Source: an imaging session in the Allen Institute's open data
# The neuron that dropped out: motor cortex while noise earns the water

A mouse was given control of a water spout through one neuron in its motor cortex. The neuron looked ideal. At rest it was the most active of the 21 recorded cells, and it fired at the leading edge of bursts shared by a small group of partners.

Its signal faded within minutes. The mouse was still rewarded on 76 of 102 trials, largely because flicker in the light measurement kept nudging the spout forward. Meanwhile four of the neuron's former partners, which controlled nothing, followed the task closely. They grew active as the spout came near and then switched off, one at the first lick and two only when water arrived.

The session therefore shows a good success rate without any sign of the intended learning. It also shows what a few cells in upper motor cortex do while an animal waits for a reward over which it has little control.

## The circuit and the task

Layer 2/3 of motor cortex is a network of interconnected excitatory neurons that combines sensory and other long-range input and drives the deeper output layers. Its cells can be trained individually. In the published version of this task, the rewarded or "conditioned" neuron roughly doubled its response within 40 trials while most other cells changed little. Its brief bursts produced most of the spout's movement in the last second before reward (Daie and colleagues, bioRxiv, 2026).

Here the cells lay 150 µm deep in the primary motor cortex of a ten-month-old male mouse. A Camk2a driver, which favours excitatory neurons, supplied the calcium indicator GCaMP8s. The indicator was tethered to ribosomes, a design that confines it to cell bodies at some cost in brightness (Grødem and colleagues, Nature Communications, 2023). The 21 hand-picked cells were imaged 58 times a second, for 100 seconds at rest and then for 21 minutes of task. A "transient" below means a brief rise in fluorescence well clear of the noise, probably a burst of spikes. Percentage rises are relative to a cell's own baseline. "Neighbours" are cells in the same field of view, at unknown distances.

Each trial began with a tone, with the spout 7 mm from its final position. Whenever the conditioned neuron's brightness exceeded a threshold, the spout advanced at a speed proportional to the excess. If it arrived within ten seconds, a lick released water. The spout withdrew at least three seconds later, once the cell was briefly quiet. The command to the spout matched this cell and no other. The mouse's earlier training is not recorded, but it licked at the approaching spout from the first trial.

## The conditioned neuron faded

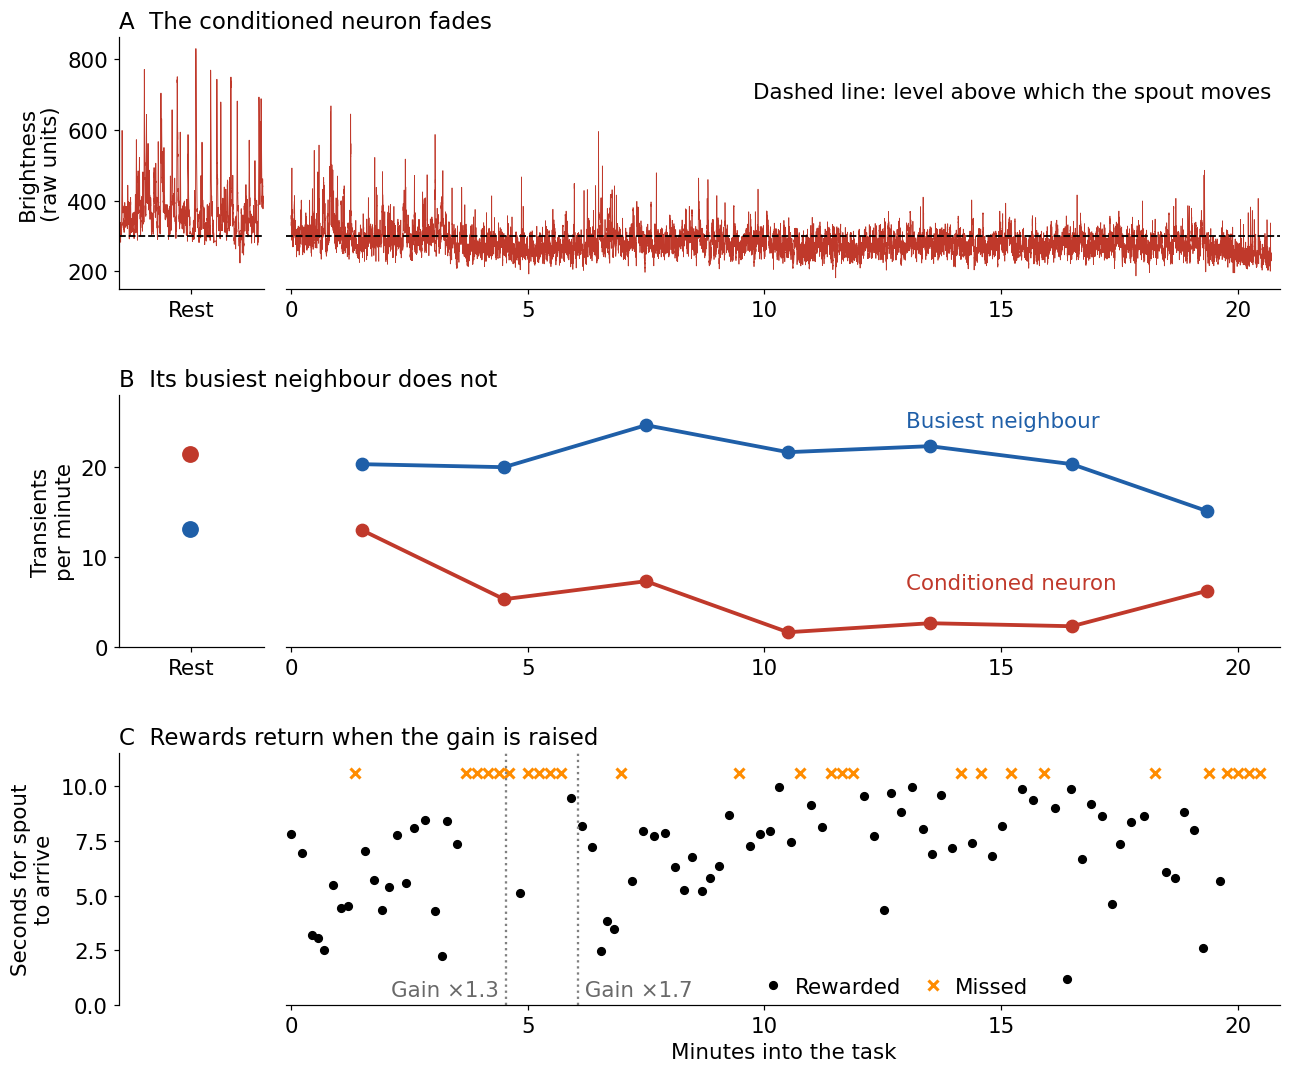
The conditioned neuron produced 21.5 transients a minute at rest, 13 in the first three minutes of the task, and 3 after minute ten (panels A and B). Picking a lively cell could explain a drop after rest, but hardly this continued decline. The transients also shrank, to a median of about half their resting size. The cell showed a small response at the start of early trials, an 11% rise over the first twenty, and none in the last seventy.

The circuit around it stayed active. The other 20 cells together produced 69 transients a minute at rest, 121 in the first three minutes of the task, and a steady 88 thereafter. So from early to late in the task they lost about a quarter of their activity, while the conditioned neuron lost three quarters. It was not alone, however: the three busiest cells lost a tenth or less, but four others lost 60% or more.

Did the neuron fire less, or did it slip out of focus? Its baseline fell by 22%, the most of any cell, while the others changed by between −18% and +19%. The image also shifted by about a pixel near minute three, just before performance collapsed. Both facts suggest that the tissue moved.

Dimming alone probably falls short. Resting activity dimmed by 22% would still yield 19 detectable transients a minute. It would have to shrink about fivefold to yield three, which is possible only if roughly three quarters of the baseline was background light. At minute 19 the cell also produced a transient as large as its typical resting one. A real loss of firing, compounded by drift, is the likeliest reading, but neither the background nor the depth of focus was reliably measured.

## It left an ensemble that carried on without it

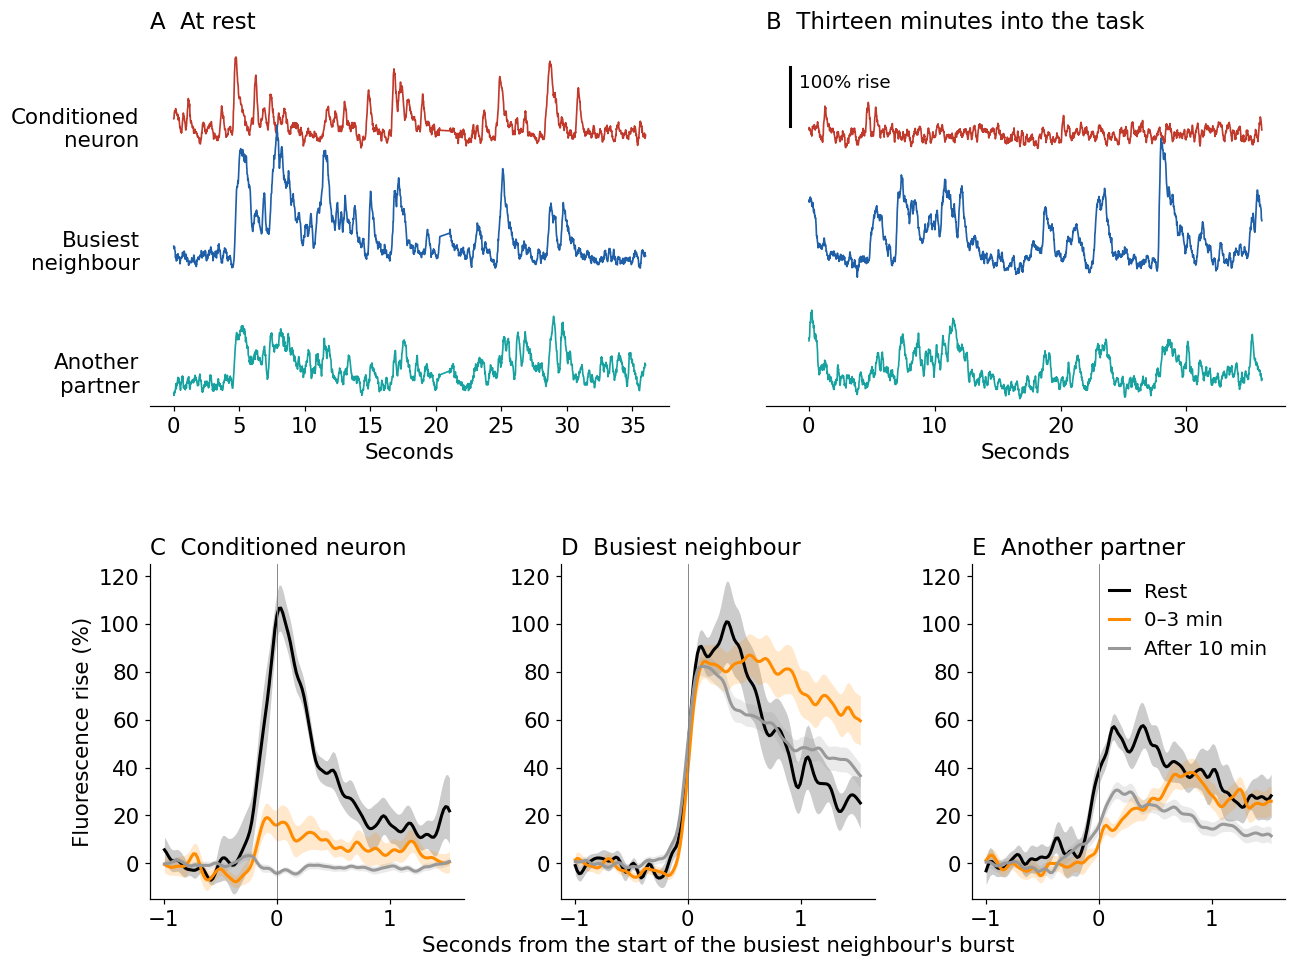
At rest, five cells rose and fell with the conditioned neuron. Their correlations with it were 0.37 to 0.48, against at most 0.25 when the traces were shifted in time. A sixth reached 0.61, but is set aside because the two may share light. The most active partner, the "busiest neighbour" in the figures, serves as a marker of the group's bursts.

The conditioned neuron joined all 11 of that neighbour's isolated bursts at rest, and its calcium rise came about 0.14 seconds earlier (95% interval 0.07 to 0.21). It joined 10 of 24 bursts in the first three minutes of the task, 6 of 54 in the next seven minutes, and 2 of 70 after that. Its rise averaged across a burst went from 66% at rest, when it peaked near 105%, to 16% early in the task, and then to nothing (panel C). Most of this loss was thus already present when its baseline had dimmed by only 15%.

The neighbour's bursts went on, more often than at rest. Three other partners kept joining them, at roughly half to three quarters of their resting strength. The fifth partner dropped out like the conditioned neuron. Its correlation with the busiest neighbour fell from 0.65 to about 0.2 as soon as the task began, and later to 0.08. That cell kept its brightness and went on firing, so cells can part company without any evident loss of focus.

The task's bursts evidently did not need the conditioned neuron. They may be different events from the resting ones, driven by different input, and no second rest period was recorded to show whether the ensemble had lastingly changed. One guess is that the conditioned neuron responds when a still animal begins to move, and that such transitions become rare or weak once the animal is continuously engaged. A neuron that is lively at rest need not be available during a task.

## Noise took over the spout

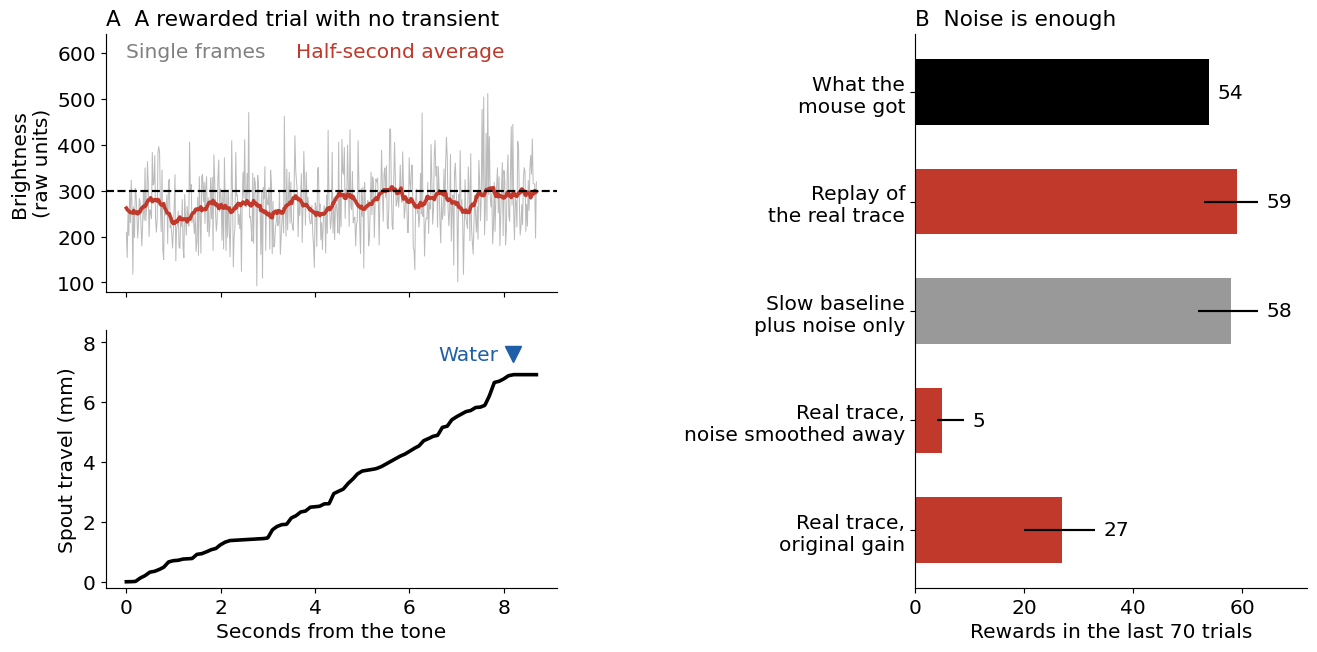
The mouse succeeded on 20 of the first 21 trials, then on only 2 of the next 11. The gain from brightness to speed was raised twice, ending at 1.7 times its original value, and the mouse then succeeded on 54 of the last 70 trials. This looks like a struggle followed by learning, but the conditioned neuron never regained its activity. No cell changed clearly at either gain step.

In 39 of those 54 rewarded trials, the conditioned neuron produced no detectable transient at all. The same was true of only 2 of the first 20 rewarded trials. A transient fell in the two seconds before water on 5 of the 54 late rewards, where chance predicts about 7. The spout crept in, covering a median of just 15% of its path in the final second.

The main cause is photon noise, the random variation in how much light is caught in each frame. Late in the session the cell's brightness averaged 279 units, the threshold was 300, and the noise had a standard deviation of 67. As a result, 36% of frames crossed the threshold. Upward flickers moved the spout forward and downward flickers never moved it back, so noise accumulated like turns of a ratchet (panel A). A small electrical offset added about a tenth of the travel.

Replaying the control rule supports this (panel B). The real trace earns 59 rewards in the last 70 trials, close to the 54 obtained. An artificial trace containing only the cell's slow baseline and matched noise earns 58 (95% range 52 to 63). The real trace averaged over half a second, which keeps the larger transients but removes most flicker, earns 5. At the original gain the unsmoothed trace earns 27.

Bursts did speed the spout at first. In the opening 21 trials the real trace brings it home in a median of 5.7 seconds, against 8.0 for baseline and noise alone. Later the difference is only 7.5 against 7.8. Yet bursts were hardly needed even at the start, when the baseline sat right at the threshold and, with noise, would have earned water on 17 or 18 of those 21 trials. The slump came when the baseline sank by a tenth, and restoring it in the replay rescues all 11 trials. That slow baseline may include steady firing too weak to resolve.

This may be why the cell never recovered, though it cannot explain the initial fading. Learning by reward requires that trials with firing turn out better than trials without it, and late in the session they scarcely did. Feedback was also blurred, because the command to the spout froze for about 0.7 seconds roughly every three seconds.

## The former partners tracked the spout's approach

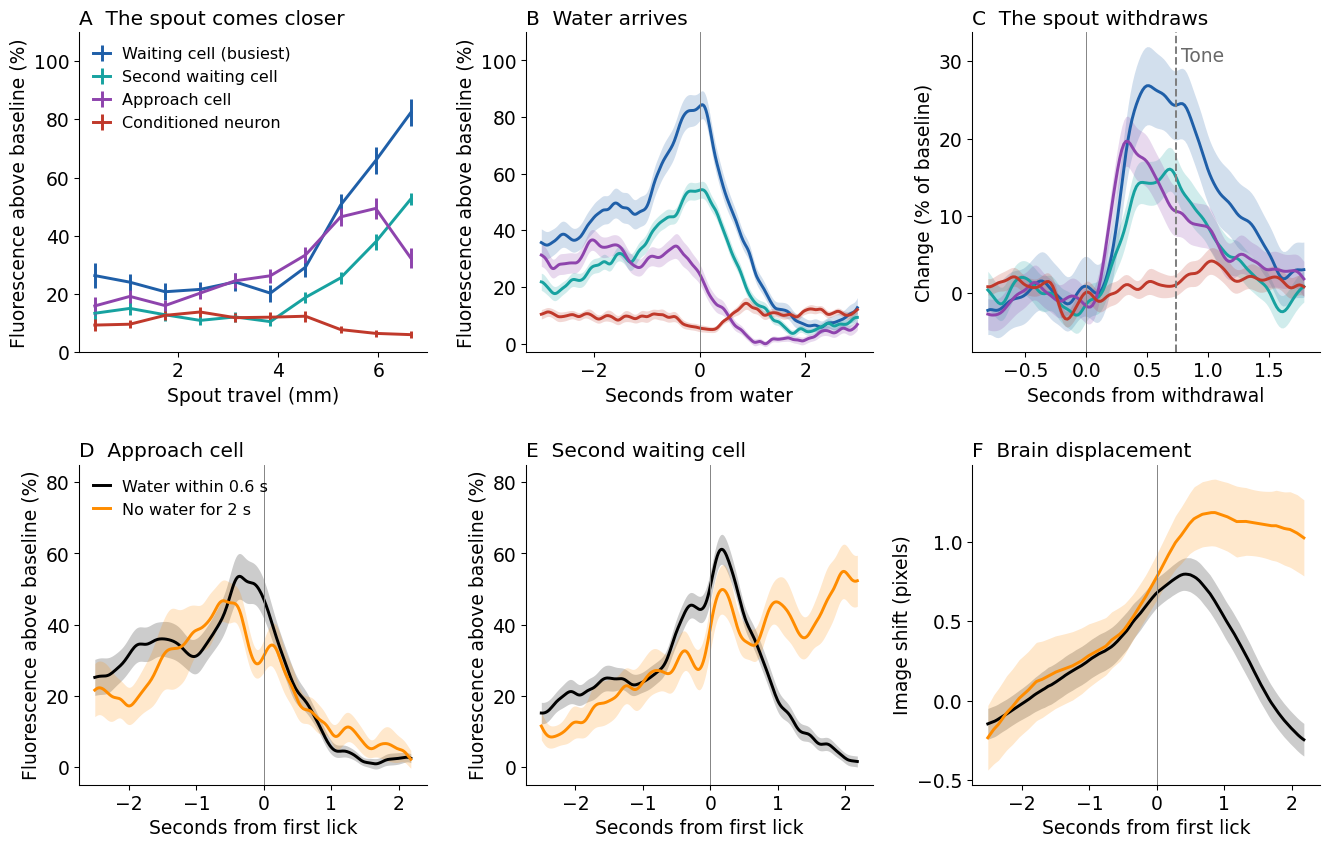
The four cells that remained in the ensemble carried the clearest task signals. Because the spout advanced at an irregular pace, its position can be separated from the time since the tone.

Two of them, called waiting cells here, changed little over the first 4 mm and then climbed steeply (panel A). One is the busiest neighbour, which went from 22% above baseline with the spout far away to 74% in the last millimetre. The second went from 12% to 49%. A third, the approach cell, peaked with 1 to 2 mm still to go and declined once licking began. The fourth resembled a weaker waiting cell. The conditioned neuron instead dimmed slightly.

On held-out trials, spout position explained 7% to 25% of these four cells' variance during the approach, whereas elapsed time explained 1% to 7%. Position was the better predictor for each cell (p < 0.001). It remained ahead before the tongue had touched the spout, although it then explained only 7% to 8%. Over the whole approach, timing relative to that first touch did almost as well as position (5% to 21%), and licks that fell short went unrecorded.

The mouse may sense the spout's nearness with its whiskers, as in the published task, and respond by preparing to lick or straining forward. The cells could reflect either the sensation or the action. Their ramp before reward resembles what a trained neuron is supposed to produce, yet it was there from the first trials, in cells with no control over the spout.

## One cell stopped at the first lick, two stopped at water

The ensemble went quiet during drinking (panel B). The waiting cells fell after 70 and 74 of the 76 rewards, and were halfway down in about 0.7 seconds. Their transient rates dropped from about 35 a minute around the spout's arrival to 5 and 2 a minute, although the mouse was still licking five times a second. Water always followed arrival within 0.2 seconds, so either could be the trigger. When a trial timed out and the spout stopped short, neither cell fell.

The creeping spout supplied a natural experiment, because it sometimes lingered within reach of the tongue before it had arrived. In 41 trials water followed the first lick within 0.6 seconds. In 13 the mouse licked a dry spout and went at least two seconds without water.

The approach cell did not distinguish the two (panel D). It peaked 0.4 seconds before the first lick and had nearly returned to baseline 1.25 to 2 seconds after it, standing at 2% with water and 7% without. The waiting cells peaked just after the first lick and stayed active if the spout was dry. The second waiting cell stood at 44% without water and 7% with it (panel E), and the busiest at 54% and 14%. Cells that burst together at rest thus mark different boundaries in the task: the end of the approach and the end of the wait.

Licking was slower on a dry spout, but the second waiting cell kept its difference when lick rates were matched (45% against 6%, p < 0.001). The evidence for the busiest cell was weaker under that test (p = 0.07).

The brain's own movement, sampled once a second, offers a clue to mechanism. It shifted by about a pixel as the spout neared, stayed displaced during dry licking, and relaxed after water (panel F). The mouse may have held a tense posture until it was paid. Image movement is unlikely to have created the signals, which consist of sharp transients with different timing in different cells. The second waiting cell's difference also survived allowing for measured movement and background light, although the busiest cell's did not.

Movement-related activity is widespread in the mouse brain, including activity tied to movements that the task does not ask for (Wang and colleagues, Nature Neuroscience, 2025). The most economical guess is that the waiting cells belong to the effort of reaching for the spout, which water ends. A signal of reward expectation would look much the same.

## The spout's departure woke the ensemble before the tone

Between trials the spout withdrew quickly, starting about 0.74 seconds before the next tone. Four cells responded clearly: the approach cell, both waiting cells and one cell from outside the resting ensemble. They rose by 16% to 27% and reached half their peak 0.2 to 0.3 seconds after the spout began to move (panel C). The responses persisted in the 51 withdrawals with no lick nearby. No cell showed a clear additional rise to the tone, though the nearly fixed delay makes a small one hard to exclude.

This response waned. In the busiest neighbour it shrank from 46% after early rewards to 13% after late ones (p = 0.001 for the trend), while that cell's activity just before water slipped only from 78% early to 67% later. After missed trials no cell responded reliably, although the spout then had less far to go and the waiting cells were often still active.

The same cells therefore fire when the spout arrives and when it leaves. The retreating spout may brush the whiskers again, or provoke an orienting movement that habituates or weakens as thirst is slaked. Activity just before a trial's cue might easily be read as preparation. Here most of it followed a physical event, although in early trials the busiest cell had already climbed from 7% to 38% before the spout moved.

## A few cells carried most of the task

One second of activity from all 21 cells identified the phase of a held-out trial (early approach, arrival or drinking) 73% of the time, where chance is 33%. A single waiting cell reached 63%, and three well-chosen cells reached 69%. The best single cell told arrival from drinking 93% of the time, against 94% for the whole population. The conditioned neuron managed 43% on the three phases, barely above the 41% that shuffled labels can reach.

The 17 cells outside the surviving ensemble together still reached about 64%, but weak signals deserve suspicion here. Brain displacement alone identified the phase 54% of the time. Six nearly silent cells, each with less than one transient a minute, together reached 52%. They shared a brightening of about 3% around reward, which probably came from surrounding tissue or from movement.

Taken at face value, 17 of the 21 cells were related to the task. After allowing for that shared signal and for movement, task events explained 10% to 14% of the variance in the four ensemble cells, 1% to 6% in seven others, and less than 1% in the remaining ten. Those ten include the conditioned neuron. They also include the other cell that left the ensemble, which produced 109 transients with no detectable relation to spout, licking or water.

## What the session shows

In this one mouse, four cells that burst together at rest followed the approach of a water spout and the wait for water. Two of their resting partners did not, one of them the very cell on which reward was meant to depend. The cells were few and hand-picked, so these proportions are no census of motor cortex, and the proposed roles of posture, habituation and weak feedback remain guesses. The firmest result is that bursts in the conditioned neuron and rewards came apart, while several of its neighbours went on following the spout.

